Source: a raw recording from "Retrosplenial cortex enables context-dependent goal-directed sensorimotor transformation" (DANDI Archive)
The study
The authors ask how context changes cortical activity between sensation and movement. Thirsty head-fixed mice lick for water after a whisker deflection, rewarded in only one of two background noises, or after a tone, always rewarded.

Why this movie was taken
It is one of many sessions, not chosen for its content, collected to image cortex while a blue laser is aimed at one site per trial. Awake mouse PB189 (VGAT-ChR2 inferred; laser excites inhibitory neurons); left dorsal cortex through the skull, widefield, no single cells. jRGECO1a: brighter means more population calcium, but blood volume also alters brightness; a bright spot under the laser is artefact. One dF/F panel, -3.2% (black) to +9.5% (white), no haemodynamic correction. Anterior right, lateral up, midline at bottom; top right is outside the brain. Four 5 s trials are joined (jumps at 5, 10, 15 s); 0.1 s per frame; 27.8 µm pixels, enlarged 2x. Brown noise: whisker unrewarded. Events: 1 s whisker; 6 s no stimulus; 11 s whisker; 16 s tone, first lick ~16.4 s, water. Laser lasts 1 s from each time: off the left edge, except at 11 s (x 49%, y 74%). Approximate positions (x, y %): whisker S1 (36,42), auditory (26,18), tongue/jaw M1 (74,52), whisker M1/M2 (70,81), retrosplenial (43,90).

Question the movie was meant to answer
Does cortical brightness change around each stimulus, laser period or lick, and if so where and when?

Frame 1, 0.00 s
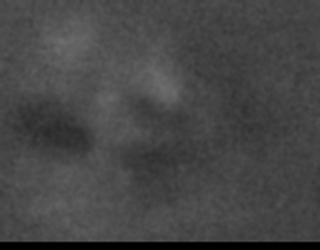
The cortex here works as a sheet of linked sensory and motor areas, and jRGECO1a reports the summed calcium of many neurons and their processes in each patch. Whisker deflection normally excites whisker S1 through the thalamus, and activity then spreads to whisker M1/M2. A tone recruits auditory cortex, and licking engages tongue/jaw M1. In this mouse, the background noise should decide whether a whisker signal is worth a lick. Under brown noise it earns nothing, whereas the tone always pays. Blue light on ChR2-bearing inhibitory neurons would release GABA and silence nearby excitatory cells, so the 11 s laser trial tests a site on the cortex, while the off-cortex trials act as controls.

One second before the first whisker stimulus, the cortex is in a quiet but uneven state, with most areas close to baseline. Lateral posterior cortex near the auditory area and a patch anterior to whisker S1, probably face or forelimb somatosensory cortex, are slightly raised. A posterior region, probably visual cortex, and a central medial region sit slightly below baseline. Whisker S1 and the frontal motor areas show no focal activation. This patchiness probably reflects spontaneous activity or small movements, but without haemodynamic correction, blood volume could also contribute.

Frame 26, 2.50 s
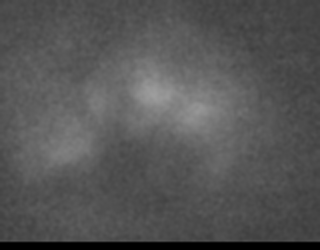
Whisker S1 gives a small local response to the deflection, and a broader active state follows more than a second later. A compact focus in whisker S1 appears within the first 0.1 s after the deflection, about 1.9% above the moment before, and fades by 1.3 s, while whisker M1/M2 rises by about 0.9% at 1.1 s. This fits thalamic input passing forward to motor cortex. A brief rise near whisker S1 at 0.4 s, before any stimulus, is larger, so one trial makes the response probable rather than certain.

The posterior edge of cortex, probably lateral visual, drops at 1.1 s, stays low to 2.0 s and recovers by 2.2 s. It is the cortex nearest the off-cortex light, so stray light reaching ChR2-bearing inhibitory neurons is a likely cause; a calcium-insensitive control animal shows no such local dimming. Auditory cortex was already dimming by 0.7 s, so part may be spontaneous. A neighbouring medial posterior patch instead brightens until 1.5 s, perhaps a visual response to the light.

Two patches anterior to whisker S1, probably face cortex including tongue/jaw S1, brighten by 1.7 s and are strongest at 2.3 s, reaching about 4.7%. This late rise probably reflects movement or arousal, with possible blood-volume contributions. Tongue/jaw M1 rises with them without its own peak.

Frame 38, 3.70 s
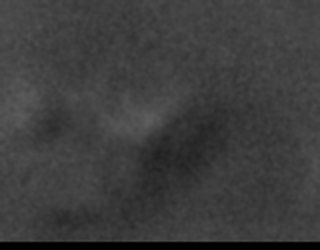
The cortex is switching rapidly between local active and quiet states, well after the whisker stimulus and laser have ended. The face patches collapse by 2.7 s, then whisker S1 and its anterior border brighten at 2.9 s. That is about 1.9 s after the deflection, too late for a direct thalamic response, so it probably reflects spontaneous activity or self-generated whisker movement.

Activity then spans somatosensory cortex and peaks at 3.2 s, at about 5.5%, in or beside tongue/jaw S1, possibly with a mouth movement. It surrounds a quieter core at 3.3–3.4 s, and by 3.5 s lies mainly in a frontal arc over tongue/jaw S1, reaching toward tongue/jaw M1. The core, close to the face patch active at 2.5 s, is now among the darkest areas, alongside posterior, probably visual, cortex. Medial posterior cortex near retrosplenial dips briefly at 3.3 s. By 3.7 s the arc has gone, leaving a dark central-to-medial band. The peak shifts back and forth, so a single travelling wave is not established.

Swings within 0.2 s are too fast for blood volume alone, so changing local firing probably dominates.

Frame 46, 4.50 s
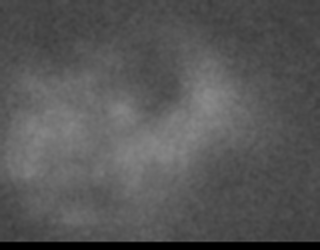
The cortex swings from a patchy, quiet state into a widespread active one, with no stimulus or laser present. Posterior, probably visual, cortex falls to a focal low at 3.8 s, begins to recover from its posterior edge by 4.0 s, and is clearly active by 4.1 s. Such a quick reversal points to synchronous loss and return of local firing more than to blood volume.

The front follows a different course: small foci near the limb areas and in tongue/jaw S1 appear at 3.8 s, fade by 4.2 s, and return at 4.4 s. By 4.5 s they join into an arc around a still-quiet core, probably face cortex. The arc shares a quiet core with the ring at 3.3 s, but posterior and medial cortex now take part, so the two patterns match only in part and a fixed network is not shown. Spontaneous activity or movement could drive either.

A small focus in or beside whisker S1 at 4.4–4.5 s comes 3.4 s after the deflection, so it is not a direct response. Medial cortex dips at 4.4 s and rebounds within 0.1 s, while whisker M1/M2 shows no focal activation.

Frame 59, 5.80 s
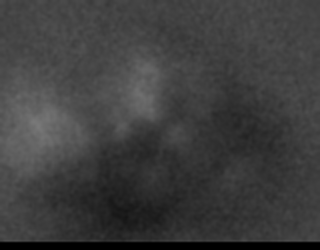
The cortex ends the first trial by shifting activity from its frontal arc toward the midline. The limb part of the arc strengthens at 4.7 s as visual cortex fades, and by 4.9 s a weaker medial band reaches retrosplenial cortex while the quiet core partly fills in. This could be a relay between connected areas, or separate areas peaking in turn.

From 5 s this is a different trial, so the change across the join is not a response. A small focus in or beside whisker S1 at 5.1–5.2 s fades by 5.4 s, and one of similar strength just anterior to it appears at 5.6 s. No whisker was deflected, so whisker cortex can activate spontaneously or with self-generated movement, at least as strongly as it did after the 1 s deflection.

By 5.8 s medial cortex falls well below baseline, a decline already under way at 5.6 s, and tongue/jaw M1 dims within 0.2 s while posterior, probably visual, cortex brightens. Local firing probably drops there without laser inhibition, since no light is on.

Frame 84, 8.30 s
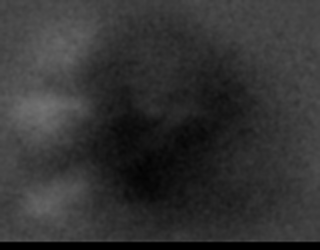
Posterior, probably visual, and auditory cortex are held down while the off-cortex light is on, then rebound. The posterior edge is strongly active at 5.9 s, drops at 6.0–6.1 s, reaches the display floor by 6.3 s and, apart from a brief partial recovery at 6.4 s, stays low to 7.0 s, before climbing above baseline by 7.2 s. This close match to the light, also seen at 1.1–2.0 s, suggests stray light driving ChR2-bearing inhibitory neurons nearest the source; a calcium-insensitive control animal shows no such local dimming. Network inhibition triggered by seeing the flash, or a spontaneous down state, could add to it.

The light does not suppress the whole cortex. Probable face cortex just anterior to whisker S1 lights up for about 0.1 s at 6.0 s, to nearly 5%, without any whisker stimulus, and medial cortex is well above baseline by 6.1 s.

Visual cortex is strongly active at 7.4–7.7 s, probably as firing resumes. By 7.9 s a strong focus returns near the same face site, while a band across tongue/jaw M1 dims. By 8.3 s that focus is gone and central and medial cortex are low, leaving only posterior patches active. With no stimulus, this suggests internal activity or movement, possibly with some blood-volume contribution.

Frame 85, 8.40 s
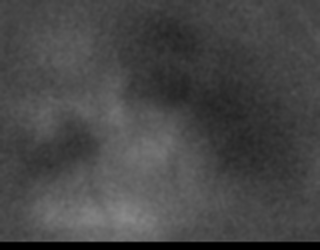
Medial and central cortex leaves its quiet phase abruptly, going from well below baseline to above it within 0.1 s. The active zone now runs from the posterior medial edge through retrosplenial cortex and up to the medial border of whisker S1, probably including limb or trunk somatosensory cortex. Many neurons probably resumed firing together, as in the medial rebound at 4.4–4.5 s. Blood volume changes too slowly to explain such a jump, and a shift in illumination is unlikely because the area outside the brain barely changes.

The recovery is selective: probable face cortex and tongue/jaw M1 stay low, and the posterior patch, probably visual cortex, fades as a quiet zone appears on its anterior medial side. Whisker M1/M2 rises only mildly, without a focal peak. With no stimulus and the light due to have ended 1.4 s earlier, spontaneous activity or movement is the likelier cause. Both regions change within one frame, so the order of recruitment is unresolved.

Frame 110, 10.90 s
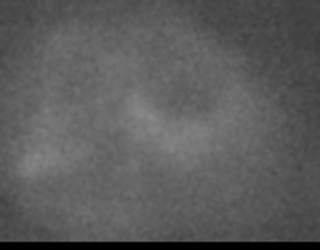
The cortex passes through a quiet phase and reignites at a few foci, then begins the next trial already active. The medial burst collapses by 8.8 s, and central and medial cortex are below baseline at 9.2 s, so that burst was brief. By 9.6 s probable face cortex and posterior, probably visual, cortex are active together, without any stimulus.

From 10 s this is a new trial. At 10.1 s one focus lies anterior to whisker S1 and another in or beside auditory cortex. The latter fades by 10.5 s and no tone was given, so it is probably spontaneous, though the background noise might contribute. Activity then broadens toward tongue/jaw M1, possibly helped by blood volume, and posterior, probably visual, cortex becomes the strongest area by 10.8 s, at about 4%. By 10.9 s cortex beside tongue/jaw S1 has quietened inside an active arc. The pattern resembles that at 4.5 s, whereas the ring at 3.3–3.4 s was centred about 0.5 mm more posterior, so an arc recurs but not always in the same place.

Whisker deflection and the on-cortex laser thus arrive 0.1 s later on a raised, shifting baseline. Dimming of this arc alone would not prove inhibition.

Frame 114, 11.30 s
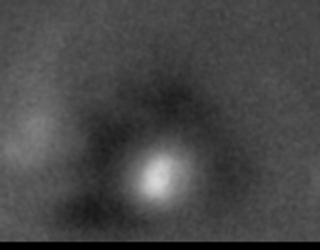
Cortex around the laser site falls quiet within about 0.2 s of light onset, as expected if driven inhibitory neurons release GABA and silence nearby excitatory cells. The intense spot is light artefact and hides calcium beneath it. Around it, tongue/jaw and whisker motor areas lose about 1% within the first 0.1 s, the arc has broken up by 11.1 s, and by 11.3 s a dark surround spans probable face cortex, the medial border of whisker S1 and cortex just posterior to retrosplenial, with milder dimming near whisker M1/M2.

The surround deepens over several frames and is strongest about 1 mm from the light. That favours inhibition plus lost excitatory input, which in other VGAT-ChR2 mice reaches beyond 1 mm (PMC6892606); light on the cortex of a calcium-insensitive control animal leaves no such surround. Face cortex was already low, however, and posterior patches were dimming at 11.0 s, so spontaneous quieting probably contributes. The posterior edge stays active, unlike under the off-cortex light at 6 s, as expected if its dimming depends on how close the light falls.

Whisker S1 holds near 2% at 11.0 s while its neighbours dim, but does not rise. Falling activity could hide a small response like the one at 1.0–1.2 s.

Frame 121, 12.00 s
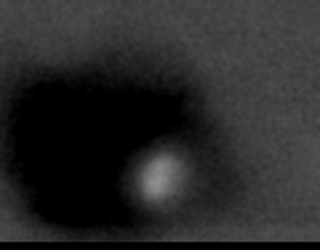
Cortex around the laser site stays inhibited, but the wider quieting comes in pulses. Probable face cortex and the medial border of whisker S1 deepen by 11.4 s and stay low, as expected from continued GABA release and lost local excitation. Whisker M1/M2, anterior to the site, also sinks to about 1.8% below baseline by 11.7 s. Whisker S1 shows no focal rise.

Posterior, probably visual, cortex and the medial cortex posterior to retrosplenial instead drop sharply at 11.5 s, partly recover by 11.6–11.8 s, then plunge below the display floor at 12.0 s with the light still visible. Steady inhibition doesn't predict that partial recovery, so network down states probably add to it, perhaps favoured by the withdrawn input. Such jumps are too fast for blood volume alone. Tongue/jaw M1 and anterolateral cortex barely change, so this is not a global shutdown.

A weak auditory-area focus at 11.5–11.8 s comes without a tone and is probably spontaneous. Posterior cortex goes quiet here about 0.5 s after light onset, much later than under the off-cortex light at 6 s, which fits spread through the network better than direct stray light.

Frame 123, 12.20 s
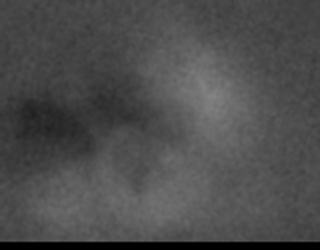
The cortex escapes its deep quiet phase as the light goes off. At 12.1 s the artefact is fading but still visible, yet most of the posterior and medial region has already climbed back toward baseline. By 12.2 s retrosplenial and medial cortex near the site are slightly above it. Renewed firing once GABA release stops, perhaps with some rebound, fits this timing; rebound after such inhibition is known in other VGAT-ChR2 mice (PMC6892606). However, medial cortex jumped similarly at 8.4 s without on-cortex light, so a spontaneous exit from a down state may contribute.

Recovery is uneven: posterior, probably visual, cortex and whisker S1 with its medial border lag below baseline, though both are rising. These lows lie away from the site, so distance from the light alone does not set recovery.

A frontal arc over tongue/jaw S1, reaching toward tongue/jaw M1, appears faintly at 12.1 s and is the strongest activity at 12.2 s, about 3%. It had sunk only about 1% below baseline, so returning input from connected areas, movement or a recurring network pattern are likelier causes than local rebound. With whisker S1 still low, this does not look like a delayed sensory response.

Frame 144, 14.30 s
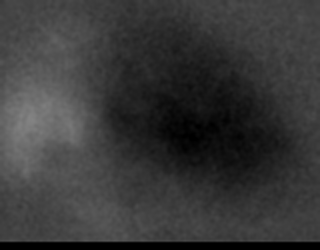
The cortex overshoots around the former laser site, then slips into alternating local active and quiet phases that end in a deep frontal shutdown. The overshoot peaks at 12.4 s, at nearly 5% in medial cortex beside the site, about 0.3–0.4 s after the light, and is still clear at 12.6 s. This fits rebound firing after inhibition, though somewhat weaker medial bursts arose without on-cortex light. It is over by 12.9 s.

A compact focus in probable face cortex replaces it, broadens toward whisker S1 by 13.2 s and fades by 13.6 s as posterior, probably visual, cortex rises. At 14.0 s the posterior region is deeply low while tongue/jaw S1 is active. By 14.3 s the pattern has reversed: visual cortex is active, and face, limb and tongue/jaw M1 areas are low, close to the display floor.

Such fast reversals suggest alternating network states rather than blood volume alone. With no light for over 2 s, they also show that deep quieting need not be laser-driven, although this low is shallower and less extensive than the 12.0 s trough. A delayed after-effect of the light is possible.

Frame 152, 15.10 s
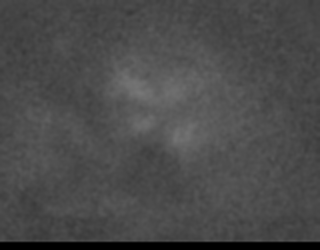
Somatosensory and frontal cortex flickers between quiet and recovering states while posterior, probably visual, cortex stays active. Visual cortex strengthens by 14.4 s, is brightest at 14.6–14.7 s and remains high at 14.8 s, probably reflecting sustained synchronous firing. Meanwhile, whisker S1, face and tongue/jaw M1 areas partly recover at 14.4 s, are deeply low at 14.6 s and rebound within 0.1 s. At 14.8 s only the lateral part, mainly face cortex, dips again. My "deep frontal shutdown" was therefore one of several brief quiet phases. They suggest a rhythmic network state, although 0.1 s sampling could disguise its true frequency, and such rapid falls are steep for jRGECO1a, so movement may contribute.

From 15 s this is a new trial, so the loss of visual activity is not a response. A focus at the anterior border of whisker S1 broadens by 15.1 s, as a low zone, probably limb cortex, turns into a weak focus within 0.1 s. No tone has sounded, so the tone trial also starts from an unstable baseline.

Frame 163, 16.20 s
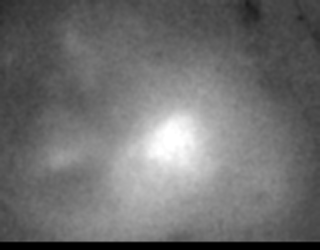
Auditory cortex responds to the tone, and medial sensorimotor cortex fires a strong, broad burst before the first lick. The auditory area rises from 0.3% at 15.9 s to 2.3% at 16.1 s, where it forms a compact focus, as thalamic drive from the tone would predict. Probable face cortex lights up at 16.0 s after fading at 15.9 s, but a similar focus came at 6.0 s without a tone.

The medial burst is clear by 16.1 s and reaches the display ceiling at 16.2 s between whisker S1 and tongue/jaw M1, probably in limb cortex. It spreads more weakly through tongue/jaw M1, whisker M1/M2 and retrosplenial cortex. It outstrips the spontaneous swings described so far, and medial cortex had been low at 15.3–15.6 s. Its core lies medial to the face focus, so it isn't simply its continuation.

The off-cortex light again dims the posterior edge at 16.1 s, but at 1 s and 6 s it produced no such burst, so light is an unlikely cause. Sharp dark marks at the anterior lateral edge appear at 16.1–16.2 s, so movement begins with the burst. The burst therefore probably reflects the tone recruiting action preparation, posture or early jaw movement, since lick detection can lag movement. One trial cannot separate tone from movement.

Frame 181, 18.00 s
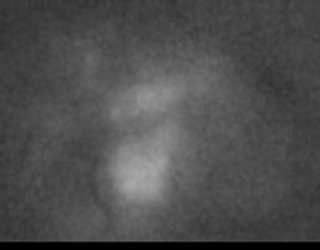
Sensorimotor cortex stays engaged through the licking period, then quiets as movement probably ends. After the first lick at about 16.4 s, the probable limb burst persists and activity spreads anterolaterally, forming a broad flank over tongue/jaw S1 and beside tongue/jaw M1 that is strongest at 16.6 s. This fits sensory feedback from the mouth and water plus jaw and tongue commands, although tongue/jaw M1, which also peaks at 16.6 s, stays below the limb core.

By 16.8 s the core extends posteromedially, and at 16.9–17.1 s its peak lies there, probably in hindlimb or trunk cortex, suggesting added postural movement. This core outlasts the off-cortex light, so it is not light artefact. The posterior edge, by contrast, stays low relative to the rest of cortex until the light ends.

Activity drops by 17.4 s and, by 18.0 s, leaves only that medial patch and a weaker one in probable face cortex. Sharp marks at the anterior lateral edge wax and wane until 17.7 s and then vanish, linking the activity to movement. Calcium decay and blood-volume changes could shape the decline. Auditory cortex shows no strong peak in this period, so the licking activity looks mainly motor and somatosensory.

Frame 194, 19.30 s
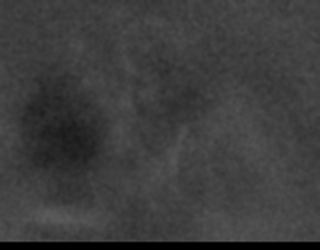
Hindlimb or trunk cortex, as the medial patch probably is, stays active for about 2 s after the first lick, then shuts off as the cortex returns to its alternating posterior states. The patch weakens at 18.2 s but regains strength by 18.4–18.6 s while probable face cortex fades. This points to renewed firing, probably from posture, grooming-like movement or body feedback, more than leftover calcium or blood volume. My reading that movement had probably ended by 18.0 s was therefore premature.

The patch shrinks by 18.9 s, as probable face cortex and posterior, probably visual, cortex briefly brighten, and is nearly gone by 19.3 s. Cortex near retrosplenial drops sharply at 19.1 s and recovers within 0.2 s, just as visual cortex turns from active to deeply low. With the light long over, these brief lows resemble the earlier spontaneous down states.

A faint focus near auditory cortex persists to 18.9 s, too late for a tone-onset response.

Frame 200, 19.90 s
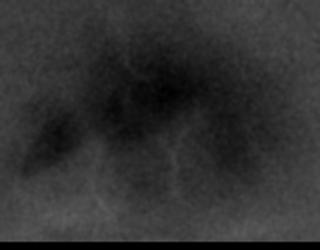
With licking-related activity gone, the cortex returns to fast, shifting active and quiet phases, ending in a broad somatosensory and frontal low. Probable face cortex lights up as a compact focus at 19.4–19.5 s. Meanwhile, the visual low deepens and quieting sweeps through medial cortex, including retrosplenial, within 0.1 s. That medial territory recovers just as fast by 19.6 s as activity broadens toward whisker S1, then lies in a band along its medial border at 19.7 s. This could be activity passing between connected areas, or separate areas peaking in turn.

By 19.9 s whisker S1, face cortex and the flank of tongue/jaw M1 have fallen together, near the display floor in places, while visual cortex stays low and medial posterior cortex stays near or slightly above baseline. The drop of about 2% in whisker S1 within 0.1 s points to synchronous loss of firing. Thin, branching, vessel-like lines across medial cortex persist through these swings, so a slower blood-volume change after licking, or slight tissue motion, probably adds to the low. No stimulus or laser is present, so deep lows can be part of the ongoing rhythm. A small low near the former laser site at 19.7 s shows that even local quieting there needs no light.

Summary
Dorsal cortex works here as linked sensory and motor areas whose local populations keep switching between active and quiet phases. Probable face and limb cortex, posterior (probably visual) cortex and medial cortex changed within 0.1–0.2 s, often without stimulus or light (3.8–4.5, 8.4, 14.0–14.7 s). Such speed points mainly to firing, with blood volume and movement as possible contributors.

The 1 s whisker deflection was followed at once by a small focus in whisker S1 that lasted about 0.3 s; at 11 s whisker S1 only held its level as its neighbours dimmed. On-cortex light at 11 s was followed by a dark surround by 11.3 s, as GABA release from driven inhibitory neurons would predict. It deepened in pulses until 12.0 s, and nearby cortex overshot baseline, peaking at 12.4 s. Off-cortex light dimmed the posterior edge of cortex in all three trials.

The tone at 16 s raised auditory cortex within 0.2 s and was followed by the strongest broad burst, in medial sensorimotor cortex. Activity spread over tongue/jaw S1 during licking, and a probable hindlimb or trunk patch lasted until about 18.9 s. Somatosensory and frontal cortex ended in a broad low at 19.9 s.

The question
Partly. The clearest change accompanies the tone and licking: an auditory rise at 16.0–16.1 s, a medial sensorimotor burst from 16.1 s, before the first lick, then anterolateral spread at 16.5–16.8 s. Movement begins with the burst, so one trial cannot separate tone, preparation and movement. Cortex around the on-cortex light darkens at 11.0–11.4 s and recovers at 12.1–12.6 s, consistent with inhibition. Fast lows also occur without light (5.8, 14.3, 19.9 s), but none is as deep and wide as at 12.0 s; the artefact hides the site itself. Off-cortex light has a reproducible local effect: the posterior edge falls within about 0.1 s and recovers as the light ends (1.1–2.0, 6.1–7.0 s; partly masked by the burst at 16.1–17.0 s). Whisker S1 responds weakly at 1.0–1.2 s, no more strongly than at 5.1 s without a stimulus; the 11 s trial is ambiguous. With no rewarded-noise trial, context cannot be tested.

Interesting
1. The off-cortex control light is probably not neutral for posterior cortex. Stray light driving ChR2-bearing inhibitory neurons is the likeliest cause: the dimming follows the light, recurs in other calcium-indicator mice and is absent in a calcium-insensitive animal. A response to seeing the flash is not excluded. I am fairly sure of the dimming, less of its cause. Test with calcium-indicator mice lacking ChR2, a shielded beam and a visual mask.

2. Probable hindlimb or trunk cortex strengthens again at 18.4–18.6 s, as face cortex fades. It could report posture or body feedback during drinking. The persistence is clear, but its cause and area are uncertain. Map the limb areas, film the body and align activity to paw movements and individual licks.

3. Thin, branching, vessel-like lines stand out within the medial cortex at 19.2–19.9 s, and more faintly at 12.5–13.5 s, each time after a strong medial burst. Delayed blood-volume change could add to the final low, although tissue motion could also reveal vessels. Confidence is moderate. Test with haemodynamic correction and calcium-independent fluorescence.

